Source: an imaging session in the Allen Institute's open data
# Inhibition in visual cortex before and after a mouse finds the water

For four minutes a mouse watched a striped pattern change every few seconds and did not take the drop of water that came with each change. Then she found the water. Within four more minutes she had stopped missing changes. Throughout, a microscope followed 511 inhibitory neurons in her primary visual cortex, so the same cells met the same stimuli before and after those stimuli became worth acting on.

The response of these cells to a change grew much longer. Yet its first, visual part stayed about the same. The added part looked like the activity that came whenever the mouse stirred, though it was weaker after a change than when she moved unprompted. Beneath these swings, more than half of the cells kept up a steady report of which stripes were on the screen, even telling apart two patterns of the same orientation.

## The cells and the experiment

Inhibitory interneurons set how strongly and for how long the excitatory cells around them fire. Other work divides them into families. Parvalbumin (PV) cells give fast inhibition near the cell body, somatostatin (SST) cells inhibit dendrites, VIP cells mainly inhibit SST cells, and neurogliaform cells spread slow inhibition. In this four-month-old female the calcium indicator jGCaMP8s was targeted to all inhibitory families at once. Any family named below is therefore a guess.

Eight planes, each 400 µm wide, were imaged about 11 times a second. I call the 306 cells at 36–186 µm "upper" and the 205 at 244–308 µm "deeper". Together they span roughly layer 1 to the bottom of layer 2/3. Cells that appeared in two planes count once. Activity is given as ΔF/F, the percentage change in fluorescence, and cell counts allow for the number of cells tested.

The session is the opening stage of training in a change-detection task, in which a static, full-screen grating turns by 90° and water arrives whatever the mouse does (Garrett et al., 2020, PMC7043888). That protocol also uses this session to position the spout, so the early water that I call "ignored" may have been hard to reach. Here there were 124 changes, 5.8–11.5 s apart, each followed about 0.11 s later by 5 µl of water. The mouse was head-fixed on a wheel. She shuffled often but ran faster than 5 cm/s only 2% of the time.

## 1. Finding the water held the network up for a minute and a half

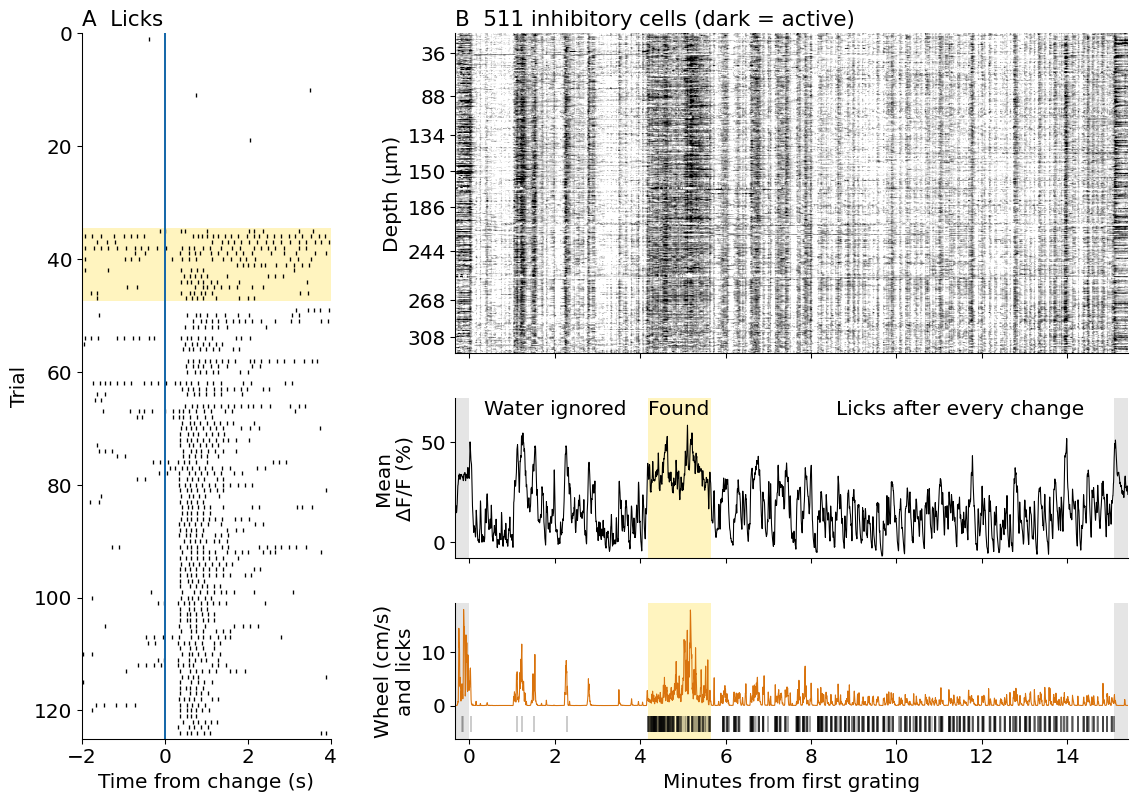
Over the first 34 changes the mouse made four isolated licks. At 250 s she began in earnest and licked 209 times in about 90 s (yellow in the figure). At first she licked almost continuously, but within about 50 s her licks were clustering just after each change. Over the next 21 trials she failed to lick promptly on six and took about 0.51 s on the others. She licked within a second of all the last 56 changes, with a median delay of 0.38 s when she was not already licking. The cue she learned may have been the grating or the sound and feel of the arriving drop, since the two always came together.

The inhibitory population entered its longest active spell of the session at the discovery. Mean activity stayed above 15% ΔF/F for 91 s, whereas the next longest spell lasted 34 s. It averaged 35%, against 14% beforehand and 13% in the final trials, and 94% of cells were more active than before.

The spell was unusual in length, but not in height. The mouse moved almost without pause during it, and earlier bouts of similar wheel movement, with no drinking, had driven the cells to 38%. Sustained arousal and movement are enough to explain the plateau. It needs no special signal for discovery.

## 2. An ignored change brought a burst, then a dip

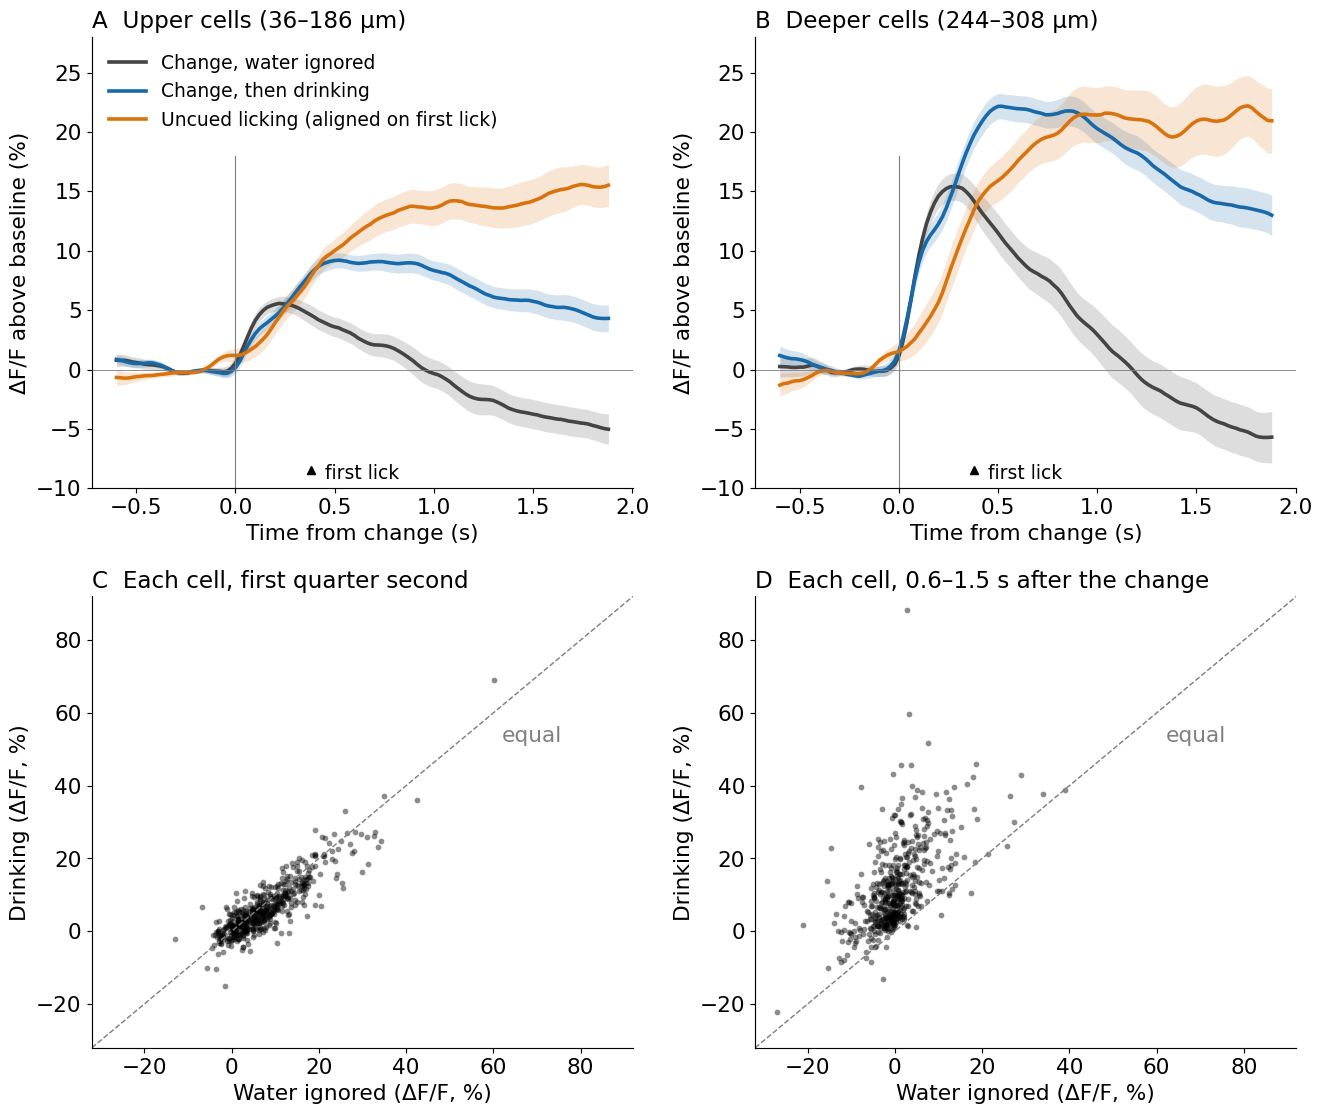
A change of grating excited 351 of the 511 cells within a quarter of a second and suppressed five. The rise began 20–60 ms after the change, before the water arrived. It depended strongly on depth. It appeared in 55% of upper cells and 89% of deeper cells, and averaged 3.8% and 9.9% ΔF/F respectively. The surrounding mesh of labelled axons and dendrites responded too and may inflate these fractions. Subtracting all of its signal left 35% and 65%, with the depth difference intact.

While the mouse still ignored the water and sat quietly, the burst peaked at 0.26 s and was gone by 1.1 s (grey curves in A and B; shading is standard error over trials). The population then sank below its starting level, by 5.3% ΔF/F at 1.5–3 s. In that window 113 cells were reliably below baseline and four above. The dip was nearly as large, 4.7%, when restless trials were included, so it does not come from picking quiet ones.

The dip mostly removed activity that was already there. It was about 7% ΔF/F when the population started active and under 2% when it started quiet. Equally active moments without a change were followed by no such fall.

The burst is probably feedforward and local excitation, which would be strongest near layer 4, where most thalamic input arrives. The dip could reflect interneurons inhibiting one another, a loss of excitatory drive after the burst, or a brief lapse in arousal. Whatever the cause, a new image left the inhibitory cells less active, two seconds on, than the old one had.

## 3. Learning added a second wave and left the first alone

The cleanest comparison is between 23 early trials on which the mouse stayed still and 31 late trials on which she started still and then drank. In the first quarter second the cells responded with 7.7% ΔF/F early and 6.4% late. The ratio, 0.83, has a 95% interval of 0.63–1.09, which permits some decline but little growth. No single cell changed reliably, and strong responders remained strong responders (correlation across cells 0.88; panel C).

At 0.6–1.5 s the picture was quite different. The mean response rose from 0.6% to 12.3% ΔF/F, with 338 cells increasing and none decreasing (panel D). The late trials started from a lower level, but early trials that started as low reached only about 2%. Across all early and late trials, restless ones included, the response rose from 0.5% to 7.1%.

Three observations tie this second wave to the mouse's own action. First, the early and late responses parted about a third of a second after the change, as the wheel began to move and around the time of the first lick. Second, on five trials during learning she shifted from rest but registered no lick for at least 3 s, and the wave came anyway, at 8–17% ΔF/F. Third, the cells that gained most were those that had responded most to spontaneous movements before she ever found the water (correlation 0.62).

The simplest account is that the mouse learned to move at the change, and that movement reached visual cortex through a pathway already in place. Nor did the visual burst clearly set her speed. Larger bursts preceded faster licks (rank correlation −0.44), but the link was no longer reliable once her prior state, the grating and the trial number were taken into account. Changes in visual selectivity that take days of training lie outside this session.

## 4. Licking recruited more inhibitory activity between changes than after one

Late in the session the mouse sometimes licked between changes, when no new drop had come. Eighteen such bouts make a good match for the 31 drinking trials. The population started from the same level, and the wheel moved equally, about 1.2 cm/s. Drinking involved more licks, a median of seven against two or three.

Even so, the uncued bouts drove the cells harder (orange against blue curves above, with the first uncued lick placed at the marker). At 0.5–1.5 s after the first lick, upper cells rose by 14.8% ΔF/F in uncued bouts and only 6.1% during drinking. Deeper cells rose by 21.6% and 16.5%. With movement, starting level and grating accounted for, 227 cells favoured uncued licking and 26 favoured drinking. Of those 26, all but one were cells with a visual burst, which the uncued bouts lacked.

Drinking always followed a change, and the few events that separate the two point to the change. On the five trials when she moved after a change but did not lick, upper cells rose by about 8%, much as in drinking. Shuffles between changes raised them by about 13% even with no licking at all.

Other work would predict an extra response to water, because reward activates most VIP cells across the cortex in mice learning an auditory task (Szadai et al., 2022, PMC9683790), and VIP cells are common at the upper depths. None stood out here. Only one cell significantly exceeded the sum of its early response to a change and its response to uncued licking. That is a high bar, however, and a reward signal could lie hidden beneath it.

Part of the shortfall may be the dip. The cells that an ignored change had pushed down furthest were the ones that fell shortest during drinking (correlation 0.71). Each cell's late response was approximated by its original visual response at full strength plus a little over half of its uncued-licking response, a mixture that accounts for 61% of the variation among cells. The new image thus seems to hold down many of the cells that movement pushes up.

Simply adding the dip covers only about a third of the gap in upper cells, and less if the early trials start equally quiet. A new image may instead scale down whatever activity movement brings, or a self-started act may carry more arousal than a cued one. Both are guesses.

## 5. After the burst, cells kept reporting the phase of the stripes

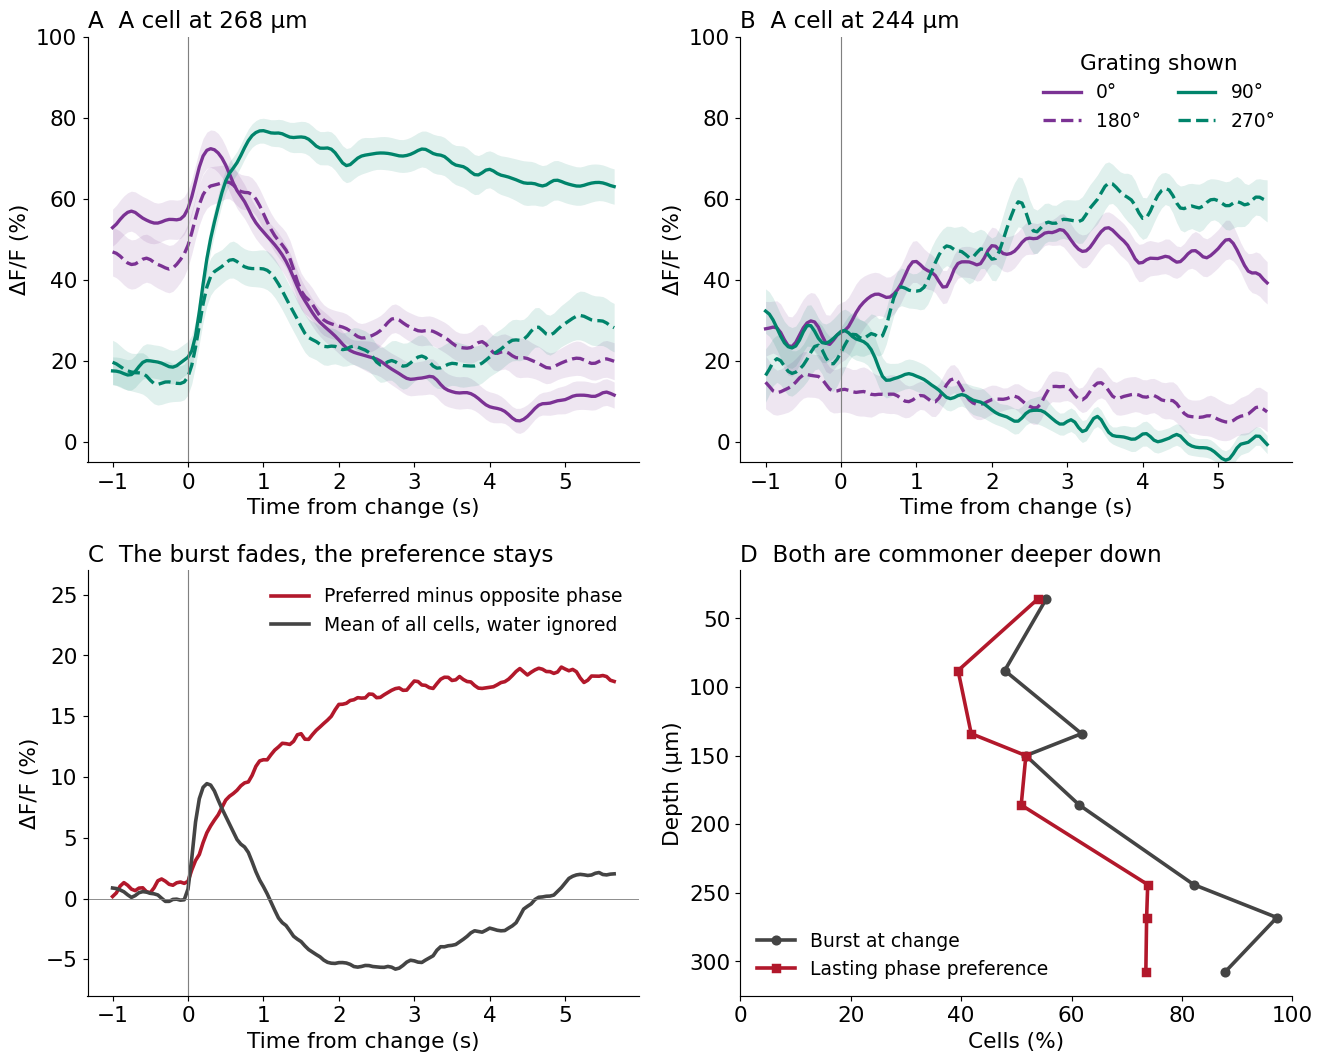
The grating took four angles: 0°, 90°, 180° and 270°. Turning static stripes by 180° keeps their orientation but can move the light and dark bars. I take each such pair to be one orientation at two spatial phases, though the images themselves were not available. A cell that cared only about orientation would treat the two alike.

Most cells did not. At 3.5–5.7 s after the change, with movement accounted for, 296 cells (58%) distinguished the members of at least one pair. Shuffled labels typically gave none. The proportion was 47% among upper cells and 74% among deeper cells (panel D), and it did not fall when the surrounding signal was fully subtracted. The cell in panel A stayed high for just one of the four gratings. The cell in panel B preferred one phase of each orientation, as a cell reporting light or dark at one spot would. Orientation mattered as well: 145 cells were more active under the 90°/270° pair and 32 under the other.

The preference outlasted the burst. More than five seconds after the change, a third of a second was enough for 225 cells to distinguish phase. On trials not used to choose the cells, the gap between preferred and opposite phase was 11% ΔF/F at 1 s, 18% at 3 s and still 18% at 5.5 s (panel C). The gradual climb may be no more than calcium accumulating. Firing inferred from the fluorescence was already selective during the burst and kept about half of that selectivity five seconds later.

The population identified the phase on 98% of held-out trials after more than five seconds of viewing, against about 50% by chance. Learning left this code intact. A readout built only from the trials when water was ignored named the correct one of four gratings on 54 of 55 late trials.

Interneurons are often described as pooling their neighbours so broadly that stimulus detail is lost. These cells kept a good deal of it. One likely reason is that the standard bars are wide, about 12° of visual angle, so a cell's pooled inputs can still favour light or dark in one region. A shared patch of screen is not the whole story, though. Cells within 60 µm of each other agreed on phase in 52% of pairs for one orientation and 66% for the other, only slightly more than distant cells did (49% and 59%). Individual wiring probably matters. Small eye movements, which were not measured, could help to keep the response fresh.

## 6. A small shuffle recruited nearly every cell

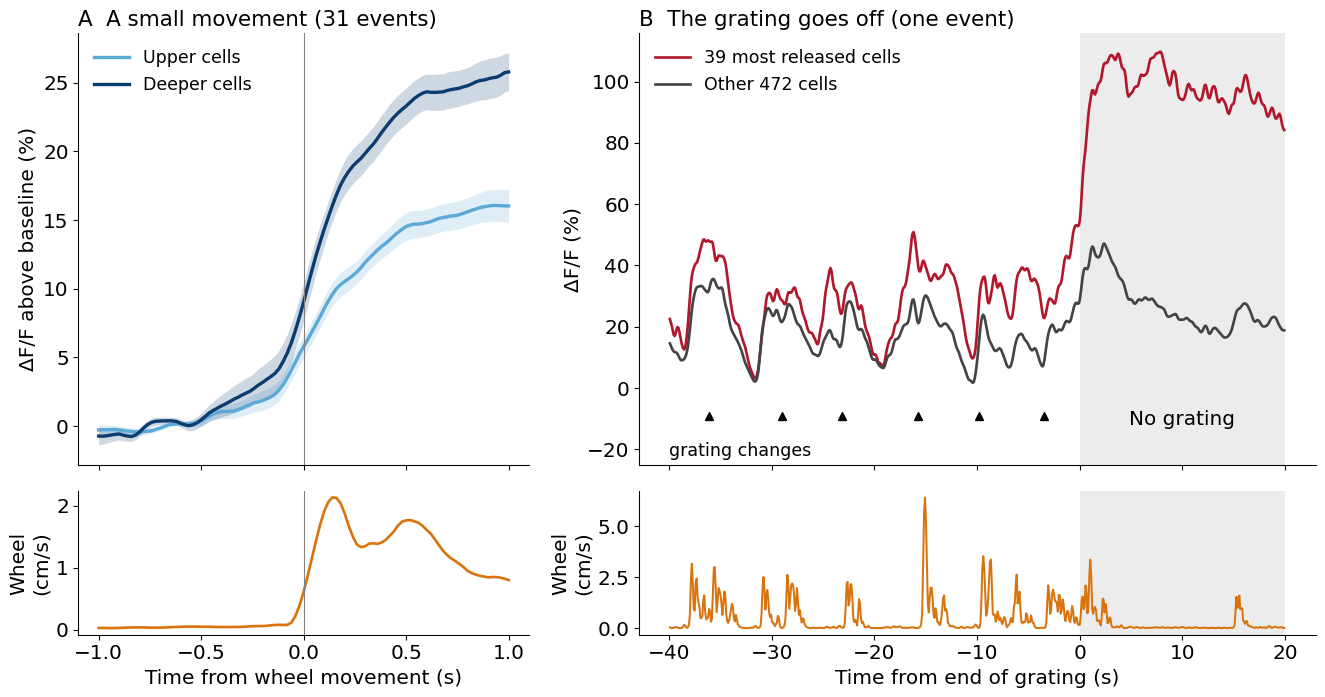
On 31 occasions the mouse stirred from rest well clear of any change. These were small acts. In the first second the wheel typically rocked back and forth through about 13 mm, for a net travel of about 3 mm. They excited 485 cells (95%) and suppressed one (panel A). The mean rise, 17% ΔF/F, was nearly twice the peak of the visual burst, and it was just as large in the 12 events without licking. Over the whole task, mean activity followed wheel movement with a correlation of 0.77.

Movement of the brain under the microscope is an unlikely cause, since it should brighten some cells and dim others. With the surrounding signal fully subtracted, 411 cells still rose and only nine fell.

The cells gave little advance notice. The population had crept up by about 2% ΔF/F a quarter of a second before the wheel clearly turned. It then rose steeply as the wheel first stirred, reaching 7% by the time the movement was clear. Strongly recruited cells followed in a fairly repeatable order, most reaching half their peak between 0.02 s before and 0.28 s after movement onset (rank correlation about 0.5 between separate sets of events). Cells with large visual bursts tended to come first. There was no reliable sweep from one depth to another, and differences in calcium handling could contribute to the order.

Cholinergic and noradrenergic axons across the cortex follow arousal and whisker movement as well as locomotion (Collins et al., 2023, PMC10238096), and they are plausible sources of so broad a drive. The near absence of suppressed cells is notable, because some PV and SST types are known to be less active during running (Bugeon et al., 2022, PMC9279161). The ever-present grating may be the reason. The simple scheme in which movement excites VIP cells and silences SST cells fits darkness but fails during visual stimulation (Dipoppa et al., 2018, PMC5946730).

## 7. Most cells rose when the grating went off

At the end of the task the grating went off, presumably leaving a blank screen, and the population became more active (panel B). The mouse moved and licked briefly. From 5 to 15 s afterwards the wheel was still, yet mean activity was 29% ΔF/F. With a grating on, it averaged 6.5% during stillness and 14–18% in the still seconds after vigorous movement, so lingering arousal probably explains only part of the rise. About two thirds of the cells stood more than five points above their usual still level, and 56 fell by as much.

At the top of this continuous range, 39 cells were more active in those ten seconds than in any ten seconds of the task, including the discovery. They averaged 99% ΔF/F, against 11% during stillness with a grating. No still period during the task set such a record in more than two cells.

This happened only once, and surprise at the altered screen may have contributed. Two separate observations suggest real suppression by the grating. The same 39 cells were already high in three still seconds before the task began, at 43% against 15% for the others. And across the population, cells with deeper dips after a change rose more at the end (rank correlation 0.40).

High-contrast gratings suppress many VIP cells while driving SST cells (Millman et al., 2020, PMC7591255), and they also suppress the related Sncg family (Bugeon et al., 2022). Release from SST inhibition is therefore a reasonable guess. The 39 cells were scattered over all depths, including 12% of the cells in the most superficial plane, so they may well belong to more than one family.

## What the circuit appears to do

In this one mouse, the inhibitory network carried three signals on different time scales. A burst lasting about a second announced that the image had changed. A steady, cell-specific pattern described the image for at least five seconds. A nearly universal rise accompanied the animal's own movement and could last from a moment to a minute and a half.

The first minutes of learning mainly altered when the third signal arrived. Once the mouse answered every change, a wave of inhibitory activity filled the period in which the same cells had previously gone quiet. The excitatory cells, which were not recorded, presumably spent the seconds after each change under quite different inhibition as a result. That difference could arise without any change to the synapses of visual cortex, simply because the animal had changed what she did.

